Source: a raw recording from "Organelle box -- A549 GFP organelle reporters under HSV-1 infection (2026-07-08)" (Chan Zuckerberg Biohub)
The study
Live human A549 lung adenocarcinoma cells, each well carrying one GFP organelle marker, were left uninfected or infected with mCherry-tagged herpes simplex virus 1 (HSV-1) at MOI 3 and imaged on a spinning-disk confocal.

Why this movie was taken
It is one of 21 infected fields (wells B5, C5) with this marker, alongside 14 uninfected control fields (A5, D5); it was not chosen for what it shows. Top left: GFP-tagged ATP1B3, a plasma membrane marker, as a maximum projection that may not span the cells' whole depth. Top right: label-free phase reconstructed from brightfield, one plane. Bottom left: the virus's mCherry, which fills infected cells, one plane. Bottom right: Hoechst (DNA), one plane. Seven frames, at 0, 3, 6, 9, 12, 15 and 18 h after virus was added; 0.351 µm per pixel. Contrast is fixed, with gamma 0.7 for fluorescence; the brightest parts can saturate. Bleaching, drift and focus are uncorrected. Cells can move, divide or detach unseen between frames, and fields of one well may overlap, so they are not independent replicates.

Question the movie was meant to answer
What, if anything, changes in the plasma membrane marker, cell shape, nuclei and viral mCherry signal over 18 h after virus is added, and when?

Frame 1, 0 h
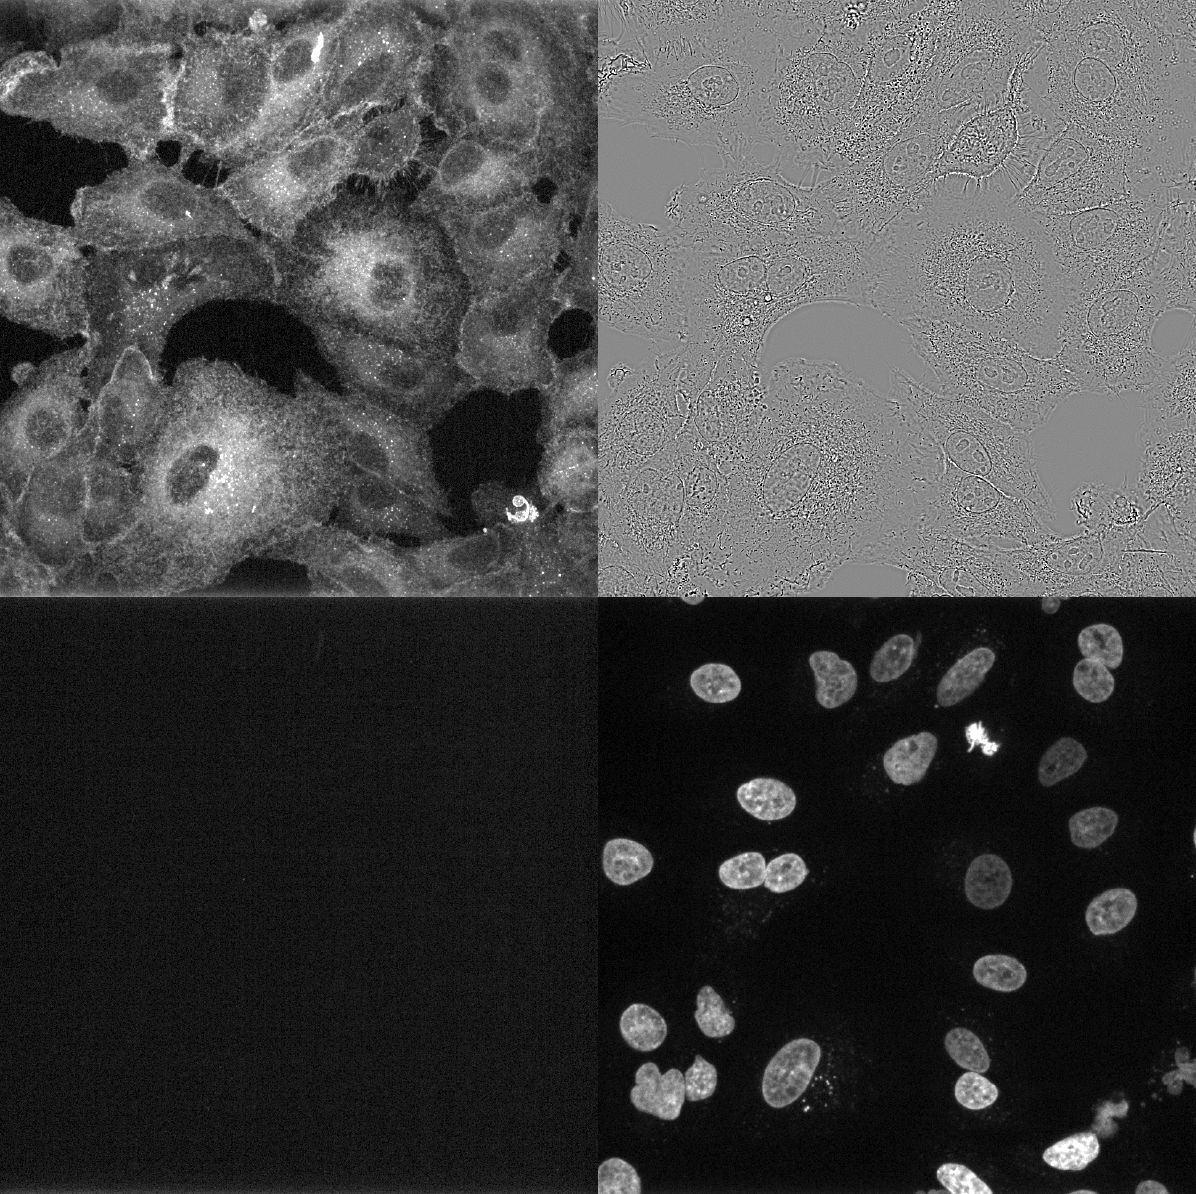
These A549 cells are a living epithelial sheet about to be challenged by HSV-1. ATP1B3 is the β3 subunit of the Na⁺/K⁺-ATPase; β subunits help the catalytic α subunit fold, leave the ER and reach the surface, where the pump maintains ion gradients. Its GFP tag therefore reports both the surface membrane and the secretory and endosomal pool supplying it. From other work, HSV-1 fuses with the cell, its capsids travel along microtubules to the nucleus, and viral genes are expressed there in waves while the host cytoskeleton, chromatin and membrane traffic are remodelled. The experiment asks when those effects reach surface, shape and nucleus.

At 0 h the cells look uninfected: none carries mCherry through its body, as expected before viral gene expression; the only trace lies over the brightest ATP1B3 patch and is probably bleed-through or autofluorescence. They are flat and well spread, leaving open gaps in the sheet. ATP1B3 covers their surfaces, marks some contacts and fine fibres between neighbours, and forms puncta beside nuclei that are probably Golgi or endosomes. Most nuclei are oval, with textured chromatin and dark nucleoli. One cell carries compact, irregular chromosomes inside a fringe of retraction fibres, so it is probably in mitosis and the culture is still cycling. Fragmented DNA and bright membrane debris near the lower gap suggest some death that predates any viral effect.

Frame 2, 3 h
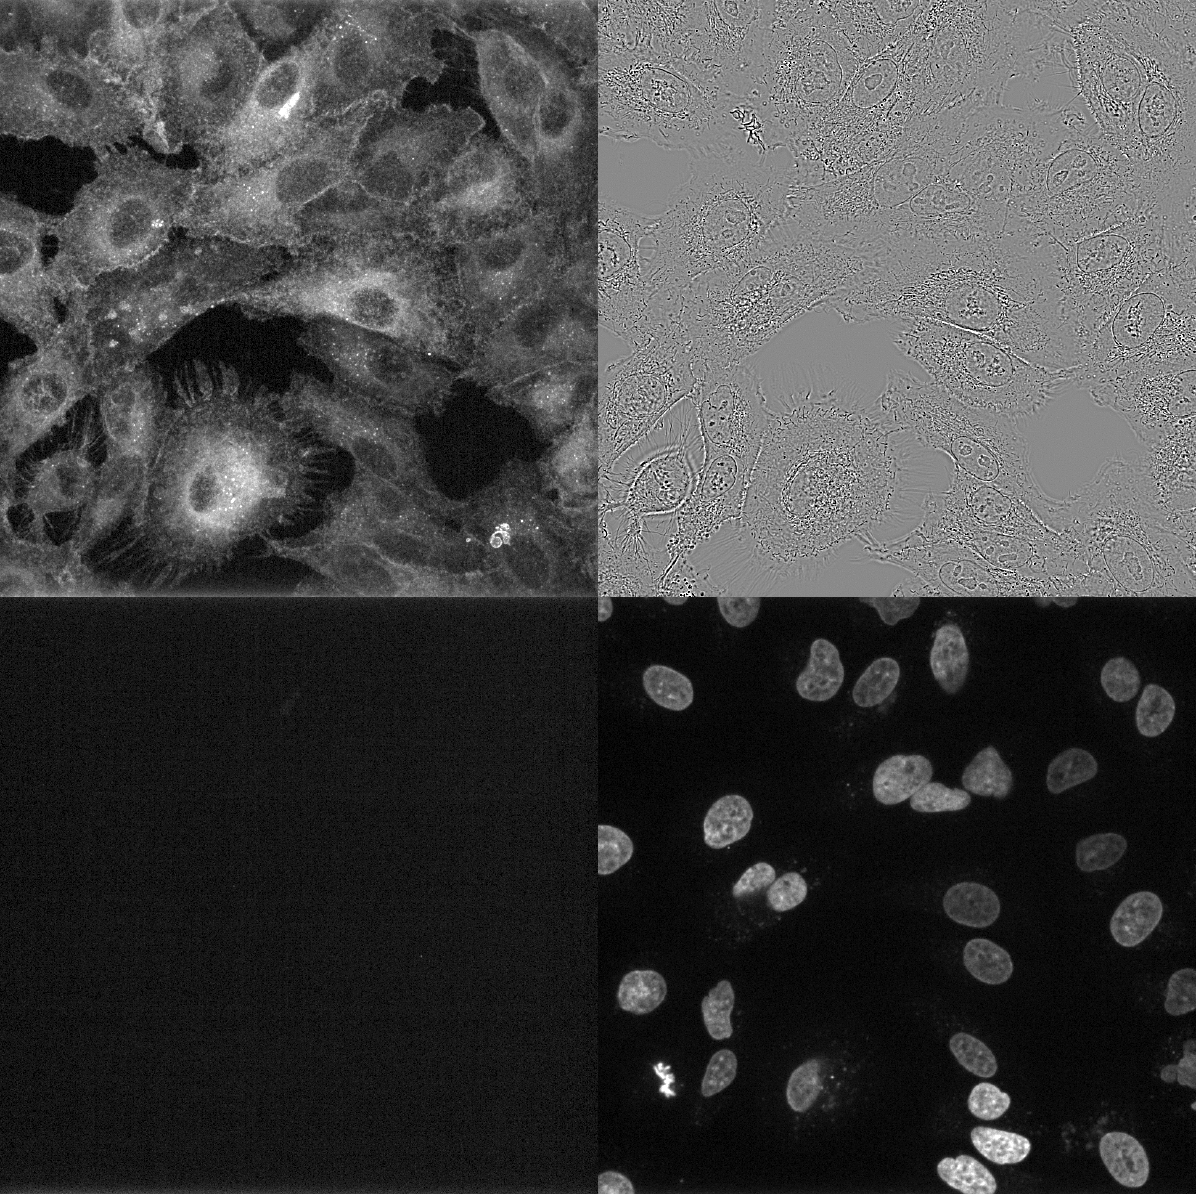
The cells are still moving and cycling, with no detectable viral reporter expression: mCherry stays at background apart from the trace over the brightest ATP1B3 patch, which was there at 0 h. Bright ATP1B3 debris in an uninfected well shows a similar trace, so it is not viral. This does not exclude entry or early viral transcription, since reporter protein needs time to accumulate and mature.

The earlier mitosis has probably finished, because its condensed chromosomes are gone and two additional interphase nuclei lie nearby. At lower left, a cell with a lobed nucleus has apparently entered mitosis: its chromosomes are compact and its body has drawn in along retraction fibres.

The large cell beside it has also pulled its margins inward, leaving ATP1B3-lined fibres attached across the widened gaps, while the broad central cell has become elongated. Actomyosin contraction and migration could explain both: uninfected cells can carry the same fringes, and this sheet as a whole still covers about 90% of the field. An early viral effect remains possible in that one cell. ATP1B3 keeps its surface and perinuclear pools and is only slightly dimmer, and interphase nuclei retain textured chromatin and nucleoli.

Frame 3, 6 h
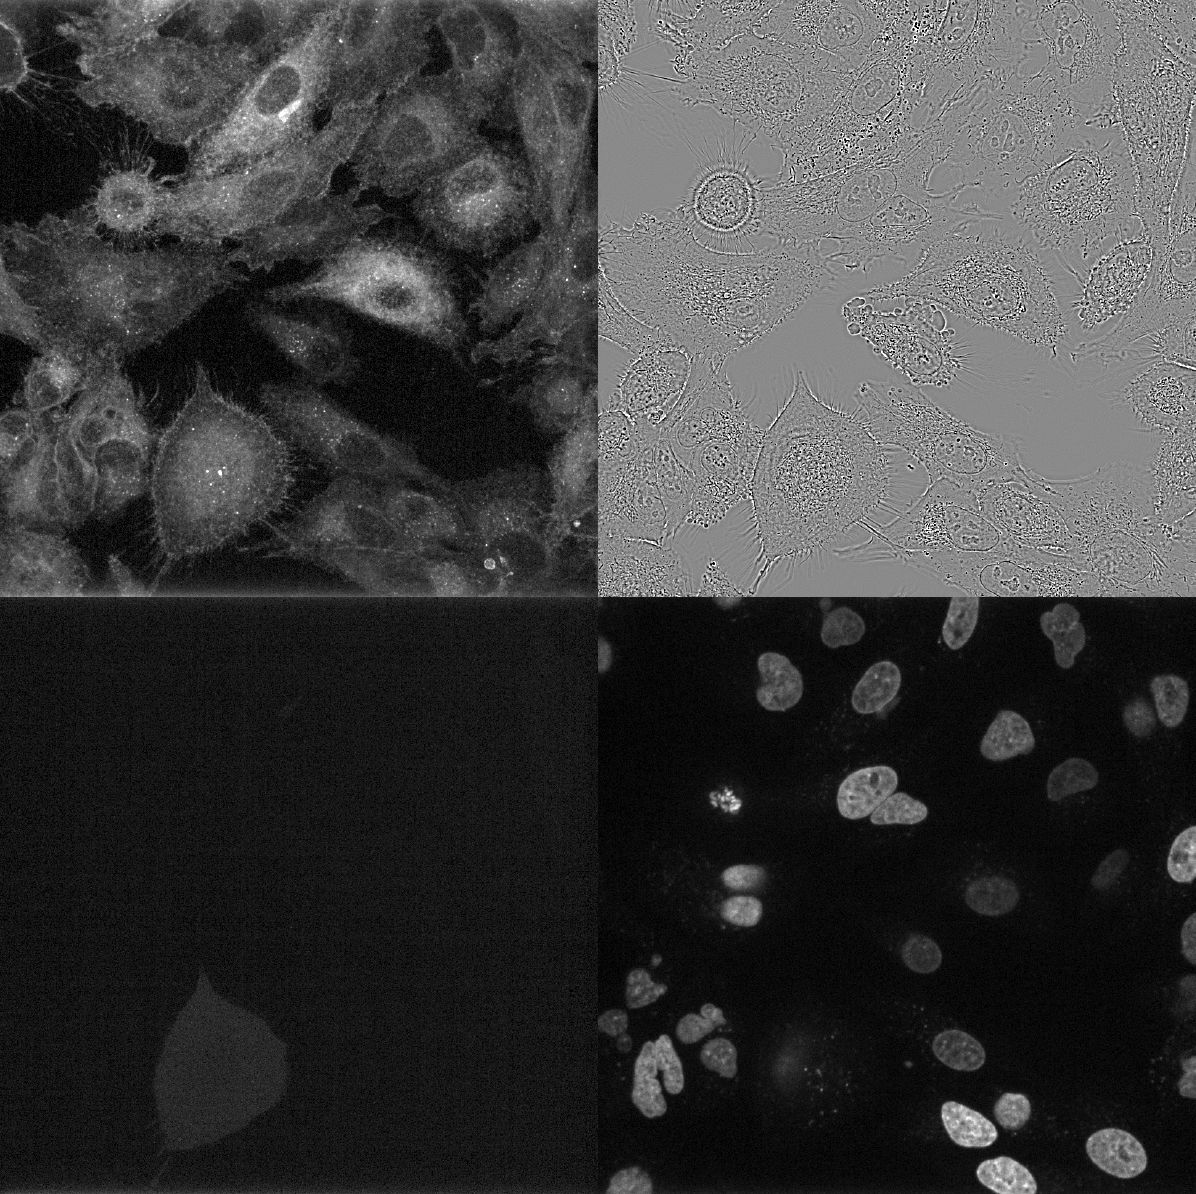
Viral gene expression has become detectable between 3 and 6 h, plainly in one cell and at the limit of detection in one at upper right. The large cell that had already drawn in its margins now carries dim mCherry throughout its body, and brighter ATP1B3 cells do not, so this is not bleed-through.

The sheet is now retracting well beyond the visibly infected cells. It covers about 79% of the field, down from 90%, and ATP1B3 per covered area is a third below its 0 h level. Two uninfected fields spread over the same time and lost only 17-18%, so bleaching and ordinary motility do not account for it; many reporter-negative cells are probably infected below detection.

The large positive cell has contracted into an angular shape fringed with short fibres. Its bright perinuclear ATP1B3 pool has become diffuse with a few large puncta, probably because the Golgi or endosomes dispersed, and its nucleus is a blur, probably lifted from focus as the cell thickened. A reporter-negative cell in the widened central gap is compact with a blebbed edge. Cycling continues: an upper-left cell has rounded up with condensed chromosomes, and paired elongated nuclei at lower left are probably daughters of the earlier mitosis. Neighbouring nuclei there are lobed or fragmented, for unclear reasons.

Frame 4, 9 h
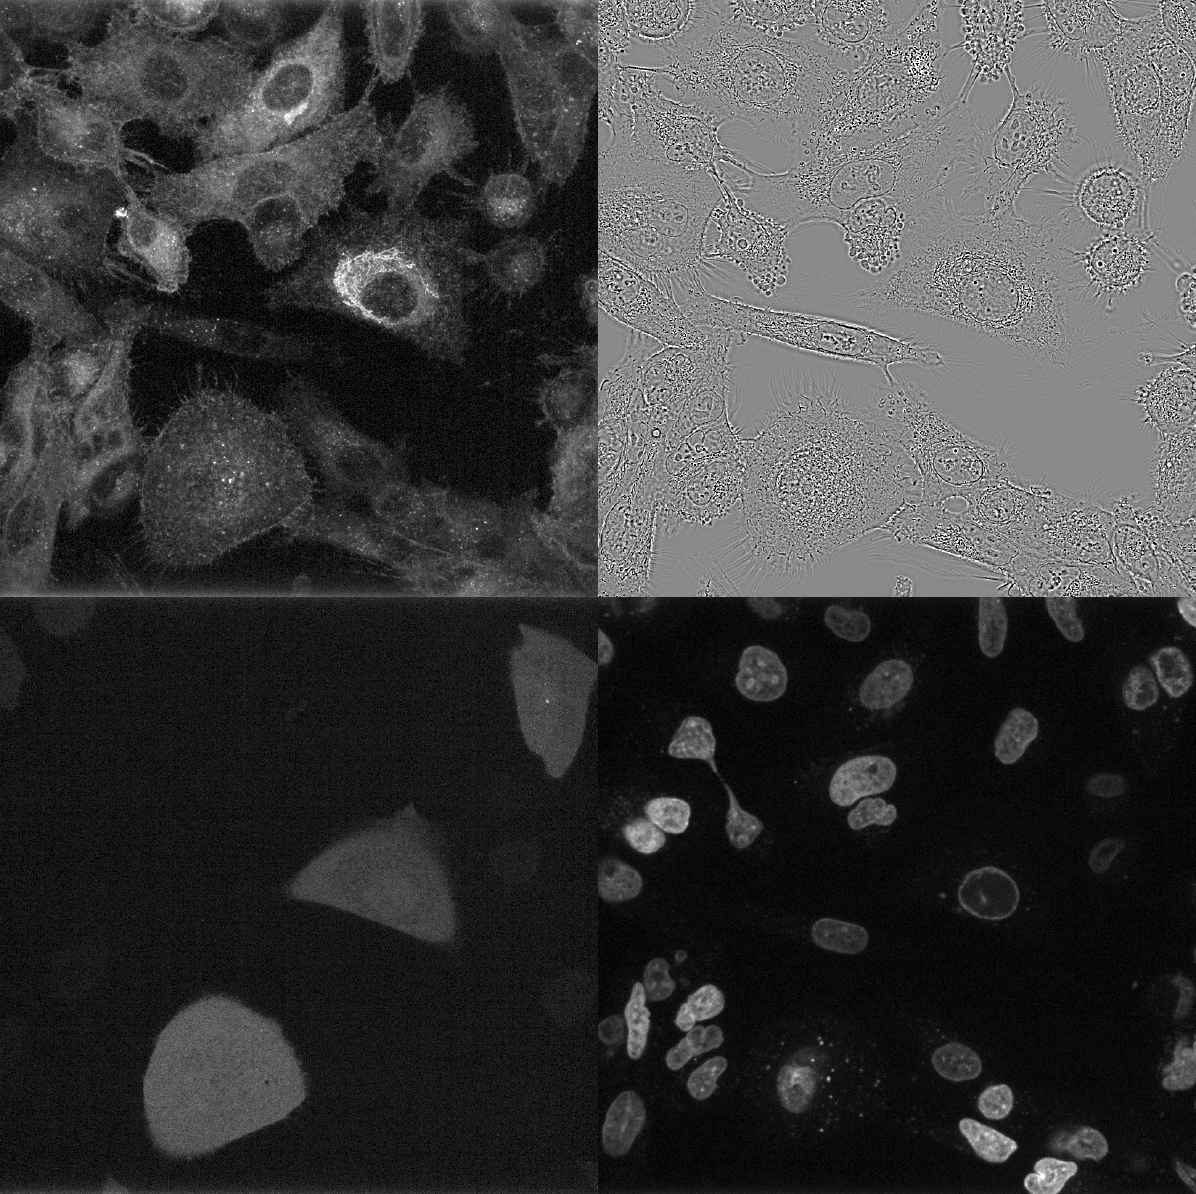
The infection is now advancing in many cells, at different paces. The first reporter-positive cell has accumulated more than four times its 6 h mCherry, the broad central cell and an adjoining pair at upper right have become strongly positive, and about eight others are faint.

The central cell shows the clearest viral effect: its nucleus has swollen from about 230 to 340 µm² in section and rounded, its interior Hoechst has halved, and chromatin is confined to a thin rim. In other HSV-1 infections, growing replication compartments push host chromatin outward like this, with nuclear enlargement (PMC6832731). The upper-right pair shows a milder form, with chromatin thickened at the rim and around dark gaps. The central cell has respread, while its ATP1B3 has gathered into a perinuclear mesh and dimmed elsewhere, probably held in Golgi or ER. The first cell, though brighter in mCherry, has scattered puncta and no emptied nucleus, so these changes do not track reporter level. It has also respread, so its earlier contraction was partly reversible.

Two cells at right have rounded without condensed chromosomes, one faintly mCherry-positive, suggesting cytopathic detachment rather than mitosis. The upper-left mitosis probably ended with daughters joined by a chromatin bridge; segregation errors also occur in uninfected tumour cells. The sheet has opened further, to about 72% cover.

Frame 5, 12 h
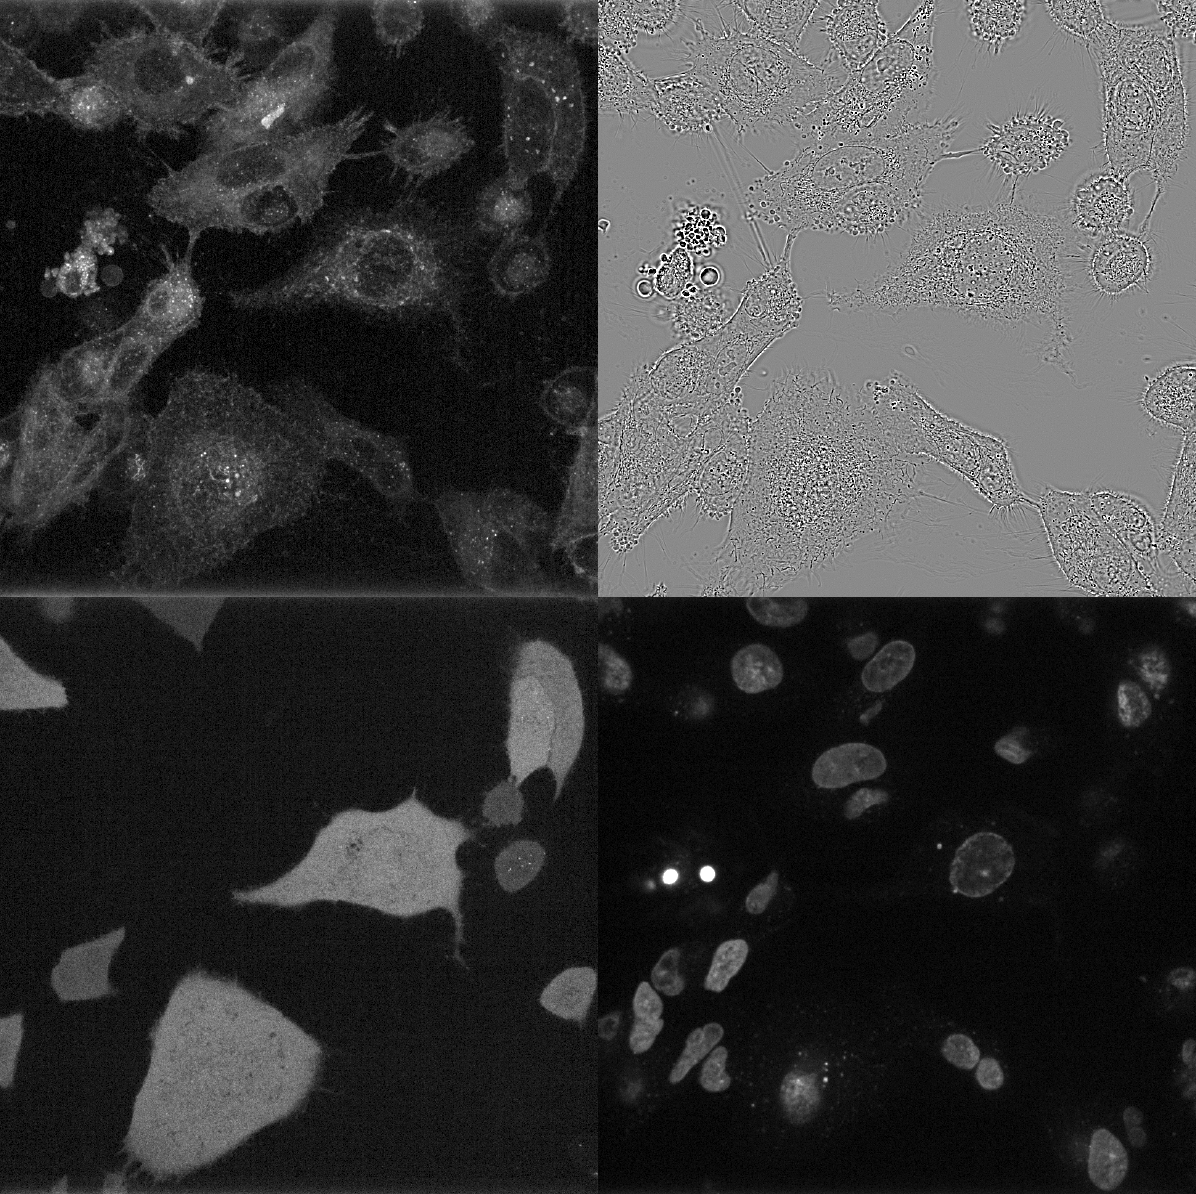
Viral gene expression is now building in cells that were barely positive before. About fifteen carry mCherry, against about a dozen at 9 h when faint ones are counted, but the positive area has grown from about 14% to 23% of the field, and the central cell has tripled its signal to overtake the first. The stagger fits unequal dose or onset at MOI 3; onset varied by over 3 h even at MOI 5 in Vero cells (PMC5671993). Late spread is also possible.

The central cell's nucleus has enlarged to about 410 µm²; it keeps its chromatin rim, but faint granular Hoechst has returned inside. Its ATP1B3 mesh has broken into puncta and its mean signal has more than halved, probably as the Golgi or ER pool dispersed, and the cell has drawn out long tails. The first cell has regathered puncta around a still-textured nucleus. An mCherry-negative cell above has lost its diffuse perinuclear ATP1B3 but keeps the compact clump it has had since 0 h.

The sheet has come apart, with cover down to about 56%. Both rounded cells at right are now clearly mCherry-positive, supporting cytopathic rounding, yet remain attached. At left a cell, probably the binucleate one spread there at 9 h, has blebbed into fragments with two condensed DNA balls, as in apoptosis. It lacks mCherry, so infection below detection, leaked reporter or unrelated death are all possible. The chromatin bridge is gone; thin fibres nearby may still tether its daughters.

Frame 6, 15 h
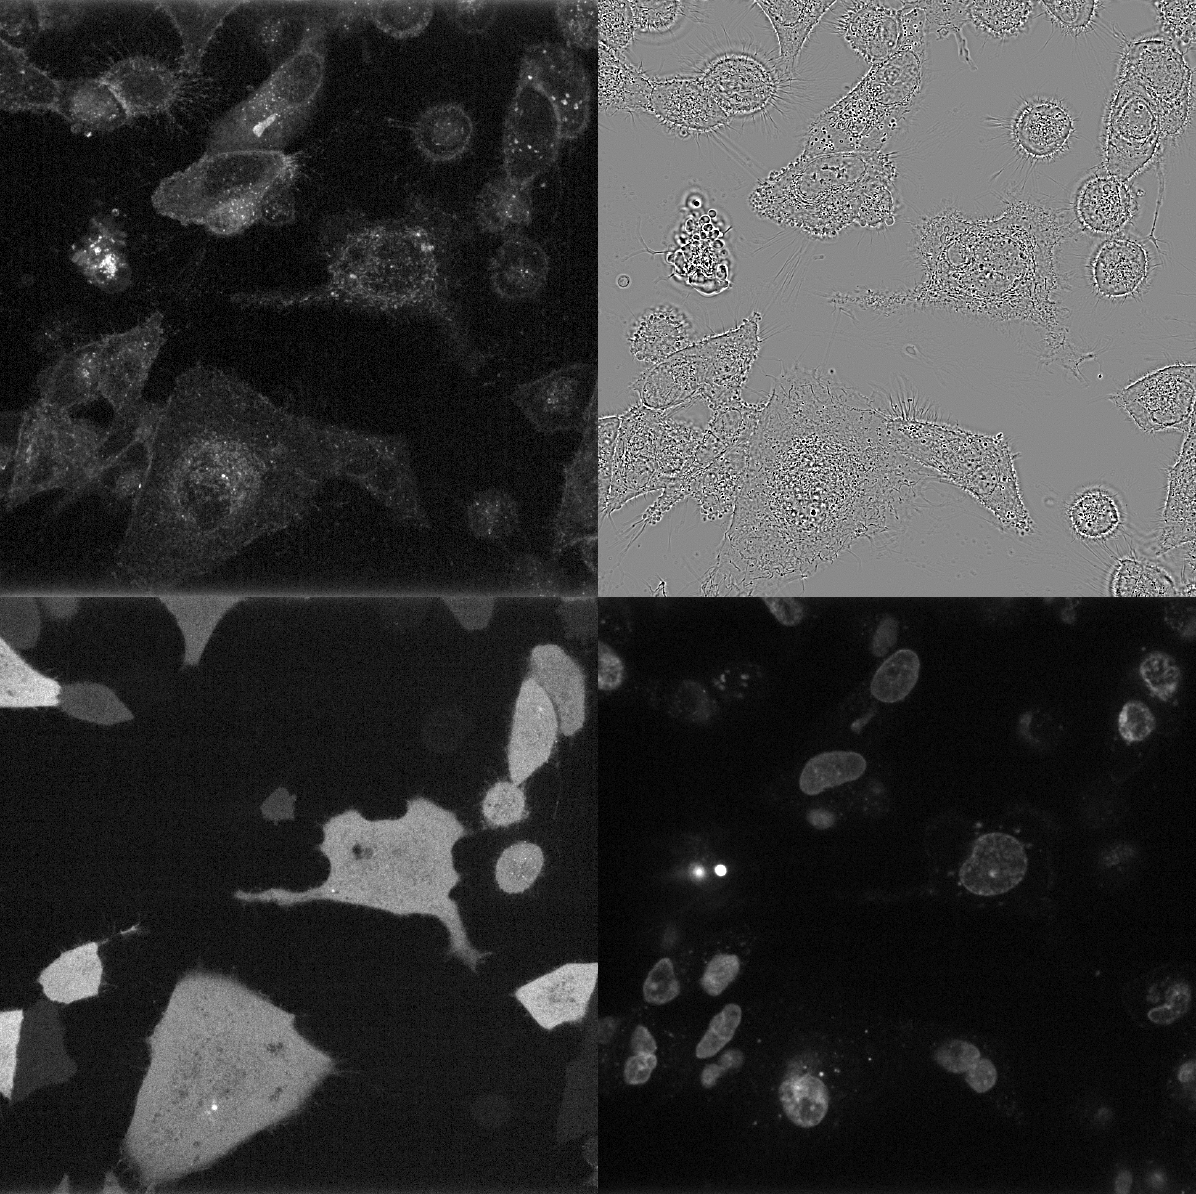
Viral gene expression is now moving through the later-infected cells while the two earliest large ones level off. About two dozen cells carry mCherry, against about fifteen at 12 h. Several at the left and right edges have overtaken the central and first cells, which gained only 15-20%, so reporter level does not simply measure time since infection.

The central cell's margin has drawn in to scalloped bays and thin tails still anchored at their tips, probably because adhesions are failing unevenly under tension. Its ATP1B3 persists mainly as perinuclear puncta. The first cell's nucleus now has coarse chromatin patches with darker gaps, and a few bright mCherry puncta have appeared over it; the upper-right pair's nuclei remain mottled. Expanding replication compartments could explain the chromatin changes.

Rounding has spread. The spiky cell above the central one has let go of its neighbour and rounded with barely detectable mCherry, as has a lower-right cell, so rounding can precede strong reporter. An upper-left cell that was flat with an intact nucleus at 12 h has rounded over clumped DNA; its mCherry is barely above background, so mitosis and early viral disruption are both possible. The apoptotic remnants have compacted, and a blebbed, mCherry-negative cell lies beside them. ATP1B3 is now dimmer in mCherry-positive areas than in negative ones, by roughly a third.

